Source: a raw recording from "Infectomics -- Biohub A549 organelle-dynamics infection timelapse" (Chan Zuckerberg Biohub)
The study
Live A549 human lung adenocarcinoma cells carrying fluorescent reporters were imaged in 3D over time on Mantis, a combined label-free and light-sheet microscope. Three conditions were filmed with this marker, 81 fields each: uninfected control (B2), dengue virus at MOI 5 (B3) and Zika virus at MOI 5 (B4).

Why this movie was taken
It is one of many fields collected to follow organelle dynamics during infection, not chosen for what it shows; it may be uneventful. This field is from the dengue well. Left: fluorescence, green = CAAX-mScarlet (plasma membrane), magenta = H2B-IFP (nucleus). Right: label-free phase of the same field, one plane. No channel reports which cells are infected. 11 frames, 120 min apart, 5 to 25 h after infection (taking the archive's 'hours post perturbation' as the first frame); 0.260 µm per pixel. The fluorescence is a projection that may not span the whole cell depth, reduced in size, gamma 0.7, fixed contrast; the brightest parts can saturate. Bleaching, drift and focus were not corrected. Fields of one well can overlap, so they are not independent replicates.

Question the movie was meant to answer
How, if at all, do cell shape, plasma membrane, nuclei and cell number change over this period in a dengue-exposed well?

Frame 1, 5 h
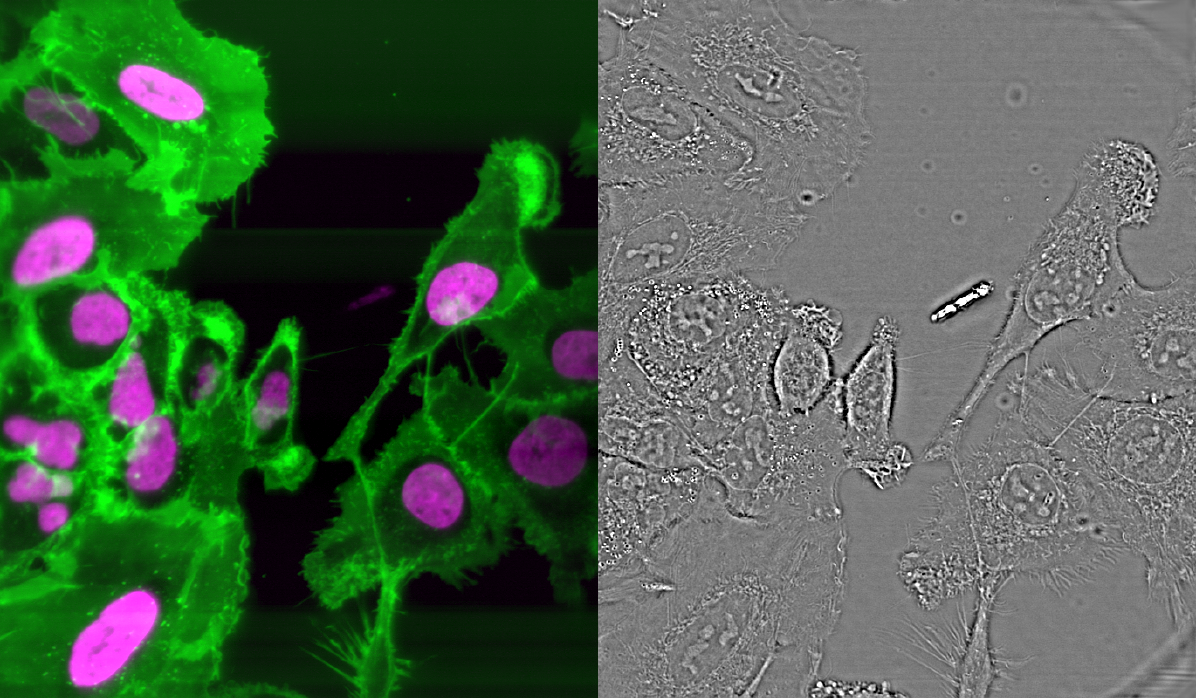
These are A549 cells, a motile epithelial line from a lung adenocarcinoma. CAAX-mScarlet is lipid-anchored to the inner face of the plasma membrane, so it outlines lamellae, ruffles and filopodia. H2B-IFP sits in chromatin and reports nuclear shape, division and chromatin collapse. In other work, dengue enters by endocytosis and replicates on remodelled ER membranes; in live U2OS cells its protease activity appears from about 8 h and is half-maximal near 14 h (PMC9640912). This movie therefore probes whether that hidden cycle eventually alters shape, membrane, nuclei or survival. At MOI 5 many cells could be infected, but none can be identified here.

At 5 h the cells look alive and well attached. Broad, flat cells border an open gap with thin, fringed lamellae, and most nuclei are smooth ovals with nucleoli that exclude H2B and stand out in phase. Across the gap, a stretched cell has a ruffled, membrane-rich end and a long, thin process, suggesting migration. Two narrow, thick cells with small nuclei sit side by side, their ruffled ends pointing in opposite directions; they are possibly recent daughters re-spreading. One cluster of lobed or fragmented nuclei at the crowded left edge could reflect faulty division or overlapping cells. Nearby, a round body about 3 µm wide with weak H2B sits just off the tip of a tapered nucleus, probably a micronucleus left by an earlier division. Since both are already present this early, they are poor evidence for dengue.

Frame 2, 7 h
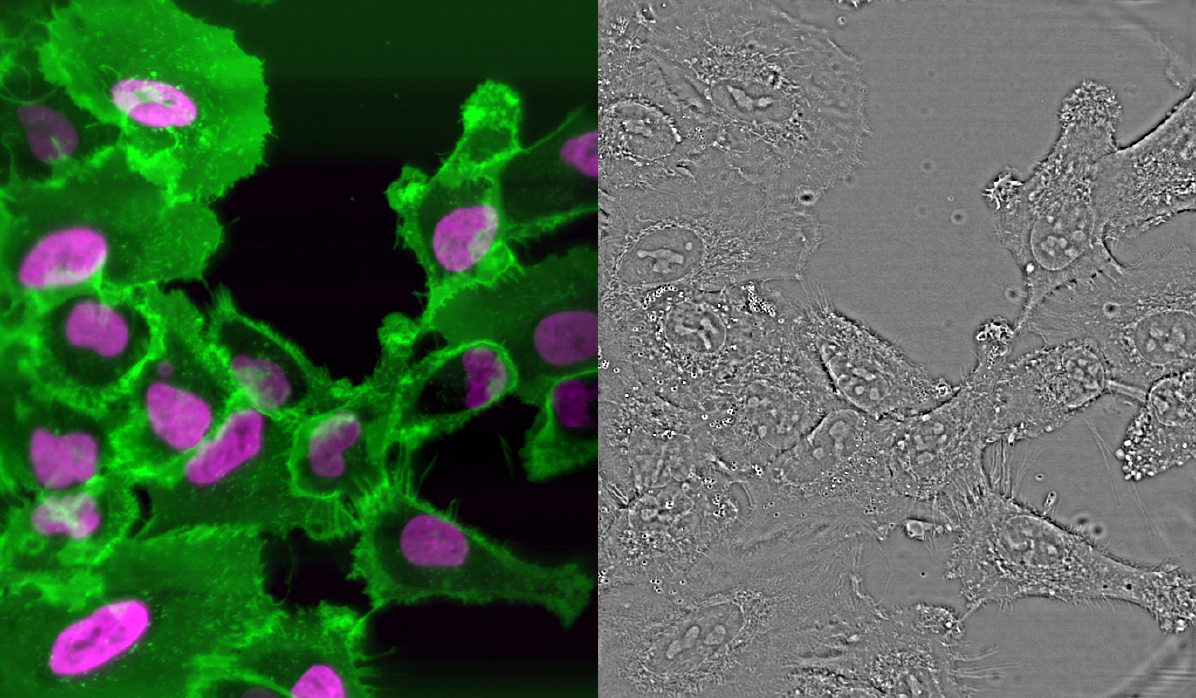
The sheet stays alive and motile, and its cells have closed the lower part of the gap by crawling and re-spreading. The stretched cell moves its body toward its ruffled end and draws in most of its long rear process, confirming migration. It now also ruffles to one side. The two narrow cells have probably become the flatter pair reaching across the gap, with larger nuclei and clear nucleoli, which fits early G1 re-spreading.

The large-nucleus cell near the right edge is no longer recognisable. In its place, two compact cells with smaller nuclei are joined by a thin straight strand in phase. The daughter nucleus lying fully inside the field has half the area and half the total H2B of the former nucleus, as an equal split of chromatin predicts. The cell probably divided between frames and left an intercellular bridge, although mitosis was not caught.

In the cluster at the left, one nucleus has drawn together into a more compact, merely indented shape, while the one below it is still lobed. At least part of the earlier shape was therefore not irreversible fragmentation. Nothing here points to dengue damage.

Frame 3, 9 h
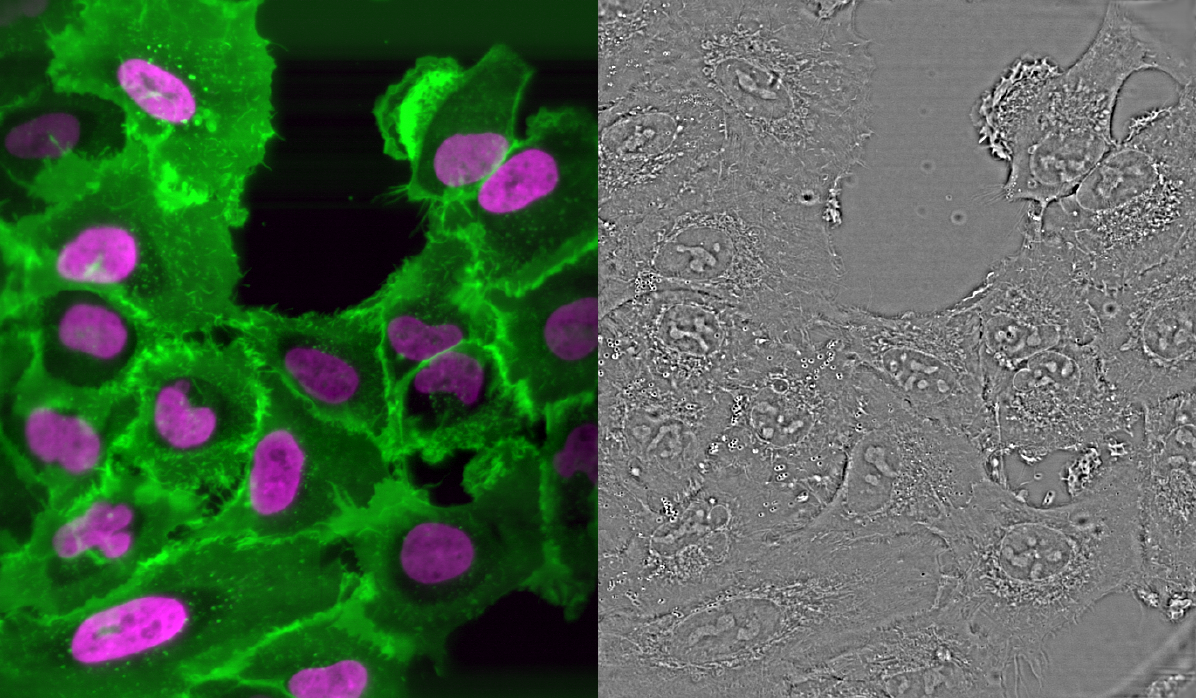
The sheet keeps sealing itself by spreading. Cells at the bottom of the gap now share a smooth, concave margin, probably held under tension by actin. The lower opening has shrunk to a small hole as neighbouring cells, still ruffling at its rim, spread into it, and the cell just below has broadened and lost its tapered end.

The migrating cell has reorganised its front. Its rear process is gone, and a CAAX-rich crescent of stacked ruffles now faces the gap, suggesting that protrusion has turned toward free space. Its neighbour's nucleus has drawn alongside.

The strand between the presumed daughters is no longer visible, which fits abscission or a broken retraction fibre. Two closely apposed, indented nuclei nearby may be shaped by crowding, but their ancestry is uncertain.

In the left cluster, the upper nucleus stays simple while the lower one remains clearly lobed, so the two are behaving differently. Beyond the cluster, the nucleus with the presumed micronucleus has become kidney-shaped, with the small body beside its notch. The nuclear count is about the same, with no mitosis, collapse or detachment, so nothing specific to dengue shows.

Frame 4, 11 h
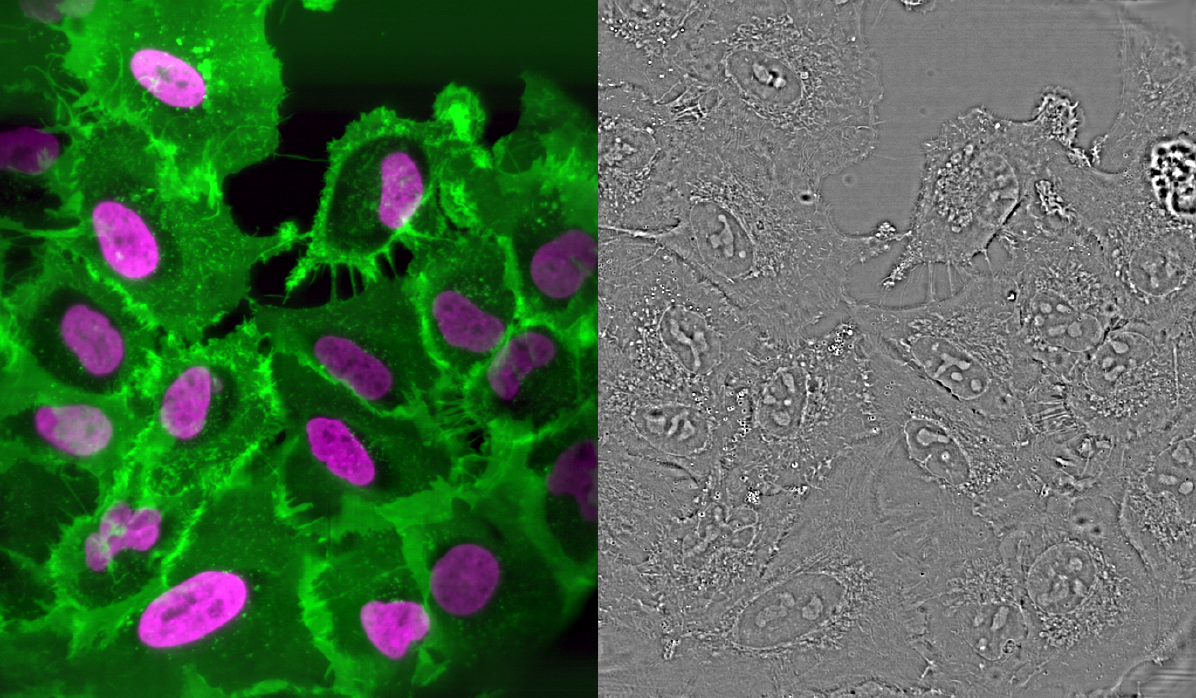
The sheet is still closing the gap. The left-hand cells spread inward, the cells below push up past their former concave margin, and the small lower hole is filled. One of the paired cells beside the gap, probably the migrating one, has moved into it. The ruffled crescent has gone, leaving a short fringe around the cell, and thin CAAX-rich strands span to the cell below. These are probably retraction fibres or adhesive tethers, so it may be pulling away there while reaching toward the left sheet. Its former partner, the brighter nucleus of the pair, is no longer in view; it may have left the field or been lost.

The two apposed nuclei have separated; one is now a smooth oval, supporting reversible shaping by crowding, while the other stays indented. The kidney-shaped nucleus has also rounded up, and the small weakly H2B-positive body that has accompanied it since 5 h now lies against its side. Its sharp outline in phase and its steady company fit a micronucleus better than a fresh bud. The left cluster's lower nucleus remains lobed.

A rounded, highly refractile body without clear H2B signal now sits at the right edge in phase. It could be a dying or dead cell, perhaps drifted in or even the missing partner; nothing links it to dengue.

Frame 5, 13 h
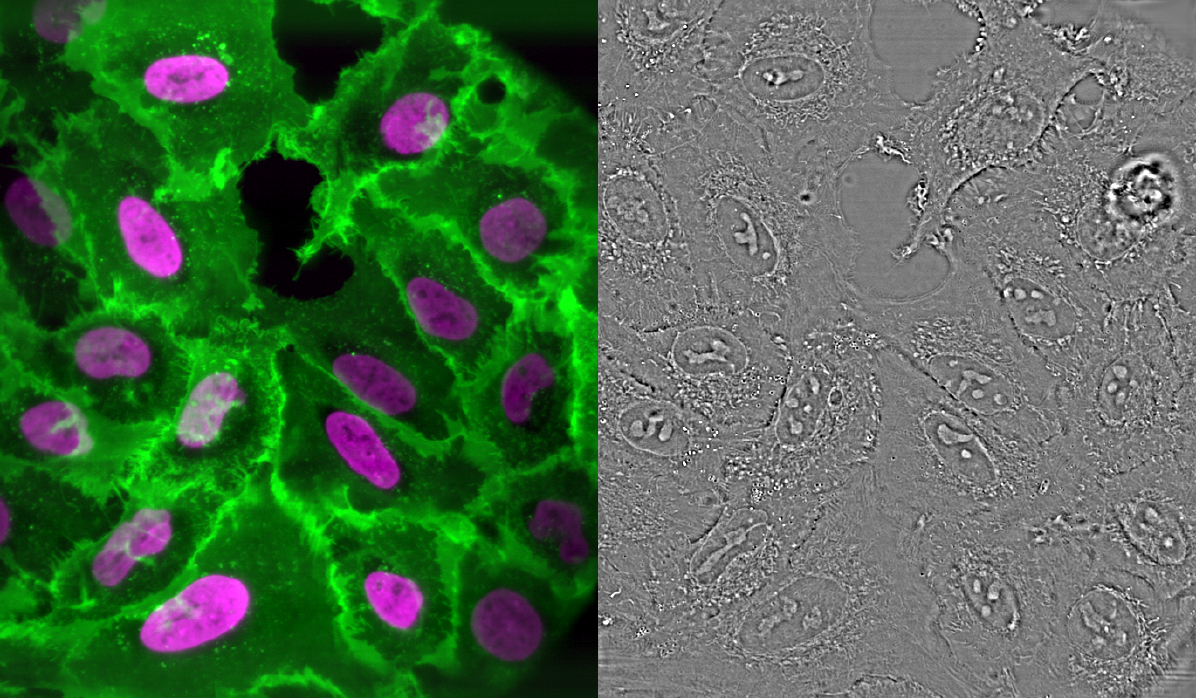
The sheet is closing the gap by making new contact across it. The migrating cell has advanced, flattened and joined the left-hand sheet, leaving a small opening ahead of it and a larger one beside its rear. Its body and nucleus have moved away from the cell below. The strands between them are gone and a fringed, CAAX-rich tail trails into the larger opening, so retraction fibres now seem likelier than stable tethers. Spreading cells also cover much of the space beyond it.

The formerly heart-shaped nucleus low in the sheet has become an oval, while one of the two once-apposed nuclei stays kidney-shaped although they are now well apart, so present crowding alone is a weak explanation. The small body beside another nucleus persists in phase, and the left cluster remains lobed.

The refractile body now overlies an intact, round nucleus, suggesting debris or a dead cell resting on a living one. Without visible mitosis or collapse, 13 h shows no clear dengue effect; an additional nucleus at the left edge probably moved in.

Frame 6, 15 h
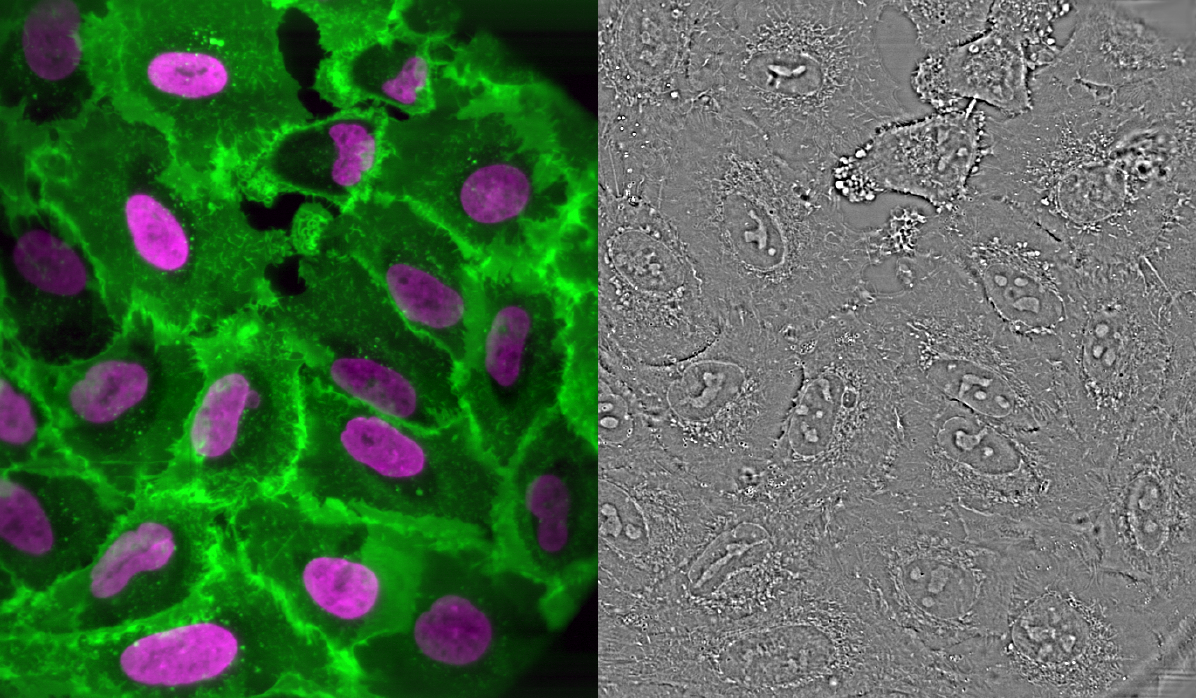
The migrating cell has probably divided between frames. Where its single nucleus lay, two compact cells now have smaller, indented nuclei and are joined by a short, straight strand in phase, probably the intercellular bridge left by cytokinesis. In the daughter nearer the gap, the nucleus sits close to its sister and is concave toward its own ruffled, bleb-like outer end. That fits early G1, when chromatin re-forms around the pole-facing side, and it makes the similar pairs at 5 and 7 h more plausible as daughters. Mitosis itself was not caught.

The fringed tail is gone, and a nucleus-free, CAAX-rich patch of small loops lies in the gap, perhaps membrane left as the cell rounded up. Neighbours have spread in, breaking the gap into small openings.

The kidney-shaped nucleus at the right has straightened, so its indentation was reversible; the presumed micronucleus persists. If this was a division, cells in this dengue-exposed field still proliferate, though the infection status of this one is unknown.

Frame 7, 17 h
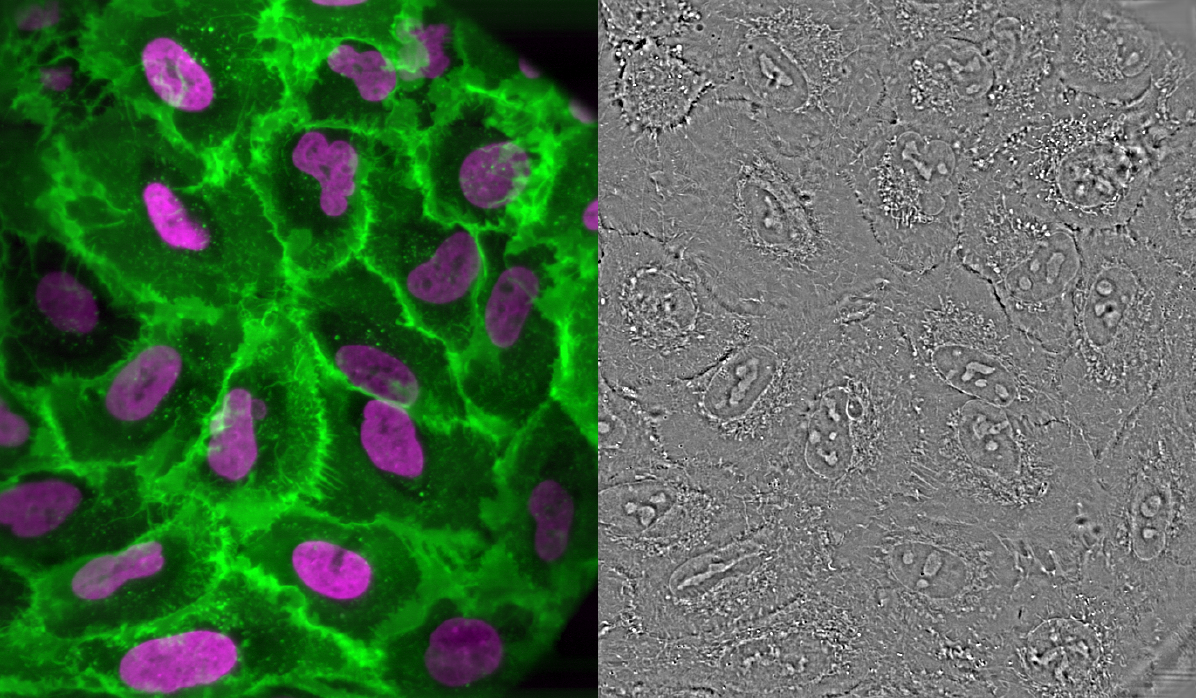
The sheet has sealed the gap. The presumed daughter has re-spread into a broad cell bordered on all sides by fringed, CAAX-rich contacts, and its neighbours cover the remaining openings. The looped membrane patch is no longer distinct; it may have been retrieved or covered.

That daughter's nucleus has enlarged but become strongly lobed, with nucleoli visible in phase. Nuclear regrowth in early G1 fits, and uneven chromosome segregation or envelope reassembly could explain the lobes. A nucleus above it, possibly its sister's, is lobed too, but the strand is gone and pairing is uncertain. Because this followed a probable division, the shape is poor evidence for dengue.

A nearby nucleus has bent from an oval into a bean along a neighbour's border, consistent with deformation by contact. The micronucleus persists.

At the upper left, another cell has probably just divided. The large oval nucleus seen there at 15 h is gone, and two small H2B masses now lie about 17 µm apart. The lower one is a short bar inside a contracted, granular cell with thin membrane strands around it, and the upper one is cut by the field edge. Two separated masses fit late mitosis better than one dying cell. Their dim signal probably means that the rounded cells rise out of the projected depth.

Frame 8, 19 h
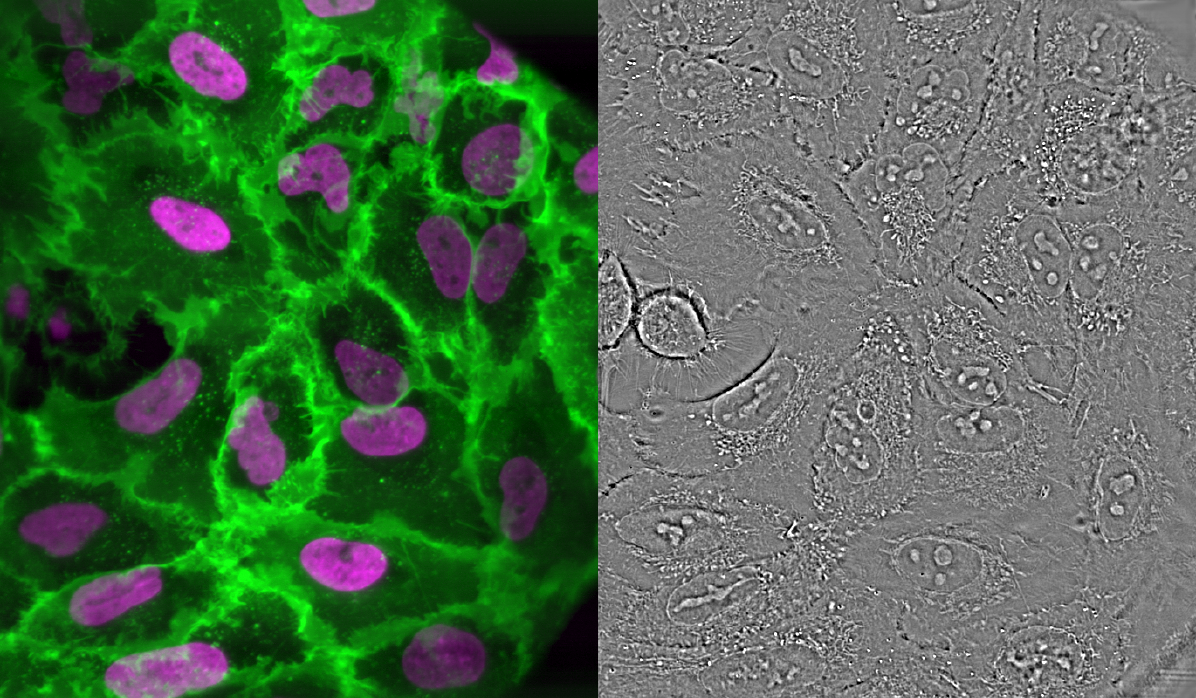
A cell at the left edge has most likely just divided. Its flat form, with one nucleus at 17 h, has been replaced by two smooth, refractile round bodies lying side by side, each near a small, compact H2B mass. Fine fibres radiate from one, as retraction fibres do when a mitotic cell pulls in but stays anchored. This fits late cytokinesis, although no metaphase or anaphase was caught and dying cells can also round up. The rounding has reopened a gap, and the neighbour below faces it with a smooth, concave edge.

The division at the upper left has run to completion. Where two small H2B masses lay at 17 h, two flat cells now have larger, irregular nuclei of similarly low H2B intensity, with nucleoli visible in phase and a thin membrane border between them. Dying cells would not re-spread like this.

The bean-shaped nucleus has straightened beside its neighbour, while another has turned and flattened against the nucleus above it, again suggesting reversible deformation. The presumed daughter's nucleus stays lobed two hours on, so its shape outlasts the first stage of nuclear regrowth; an imperfect division is one explanation. None of this identifies a dengue effect.

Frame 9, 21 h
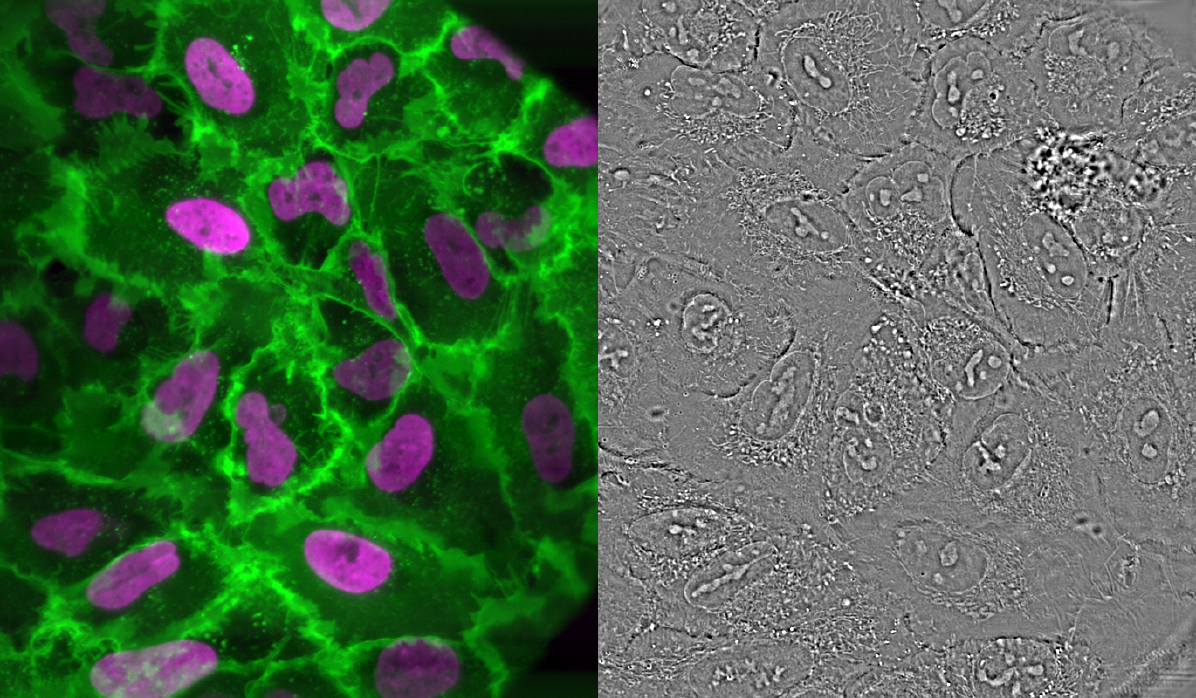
The left-edge division is now well supported: the two rounded bodies have been replaced by two flat cells, each with a larger nucleus, and they have re-sealed the gap. Late cytokinesis followed by early-G1 re-spreading fits, and dying cells would not do this. With the upper-left pair, also still flat, at least two cells in this dengue-exposed field have completed division, though their infection status is unknown.

On the right, a narrow cell is now wedged between neighbours with a slim, compressed nucleus. It is probably the squeezed cell previously seen higher up, now crawling between them. One nucleus beside it is bent into a crescent around a CAAX-poor hollow containing small membrane-bound bodies. Dark, granular material in phase, now a mass about 20 µm across and larger than at 19 h, overlaps this region. A vacuole or engulfed debris may be indenting the nucleus. One nucleus from this group is unaccounted for, so movement, overlap or death remains possible; dengue cannot be inferred.

The flattened nucleus in the centre has rounded as its neighbour moved off, supporting reversible contact deformation. The presumed daughter's nucleus stays lobed. A different cell carries the micronucleus, and its main nucleus has grown indented and lobed beside that body without dividing, so nuclear lobing here does not always follow a recent mitosis.

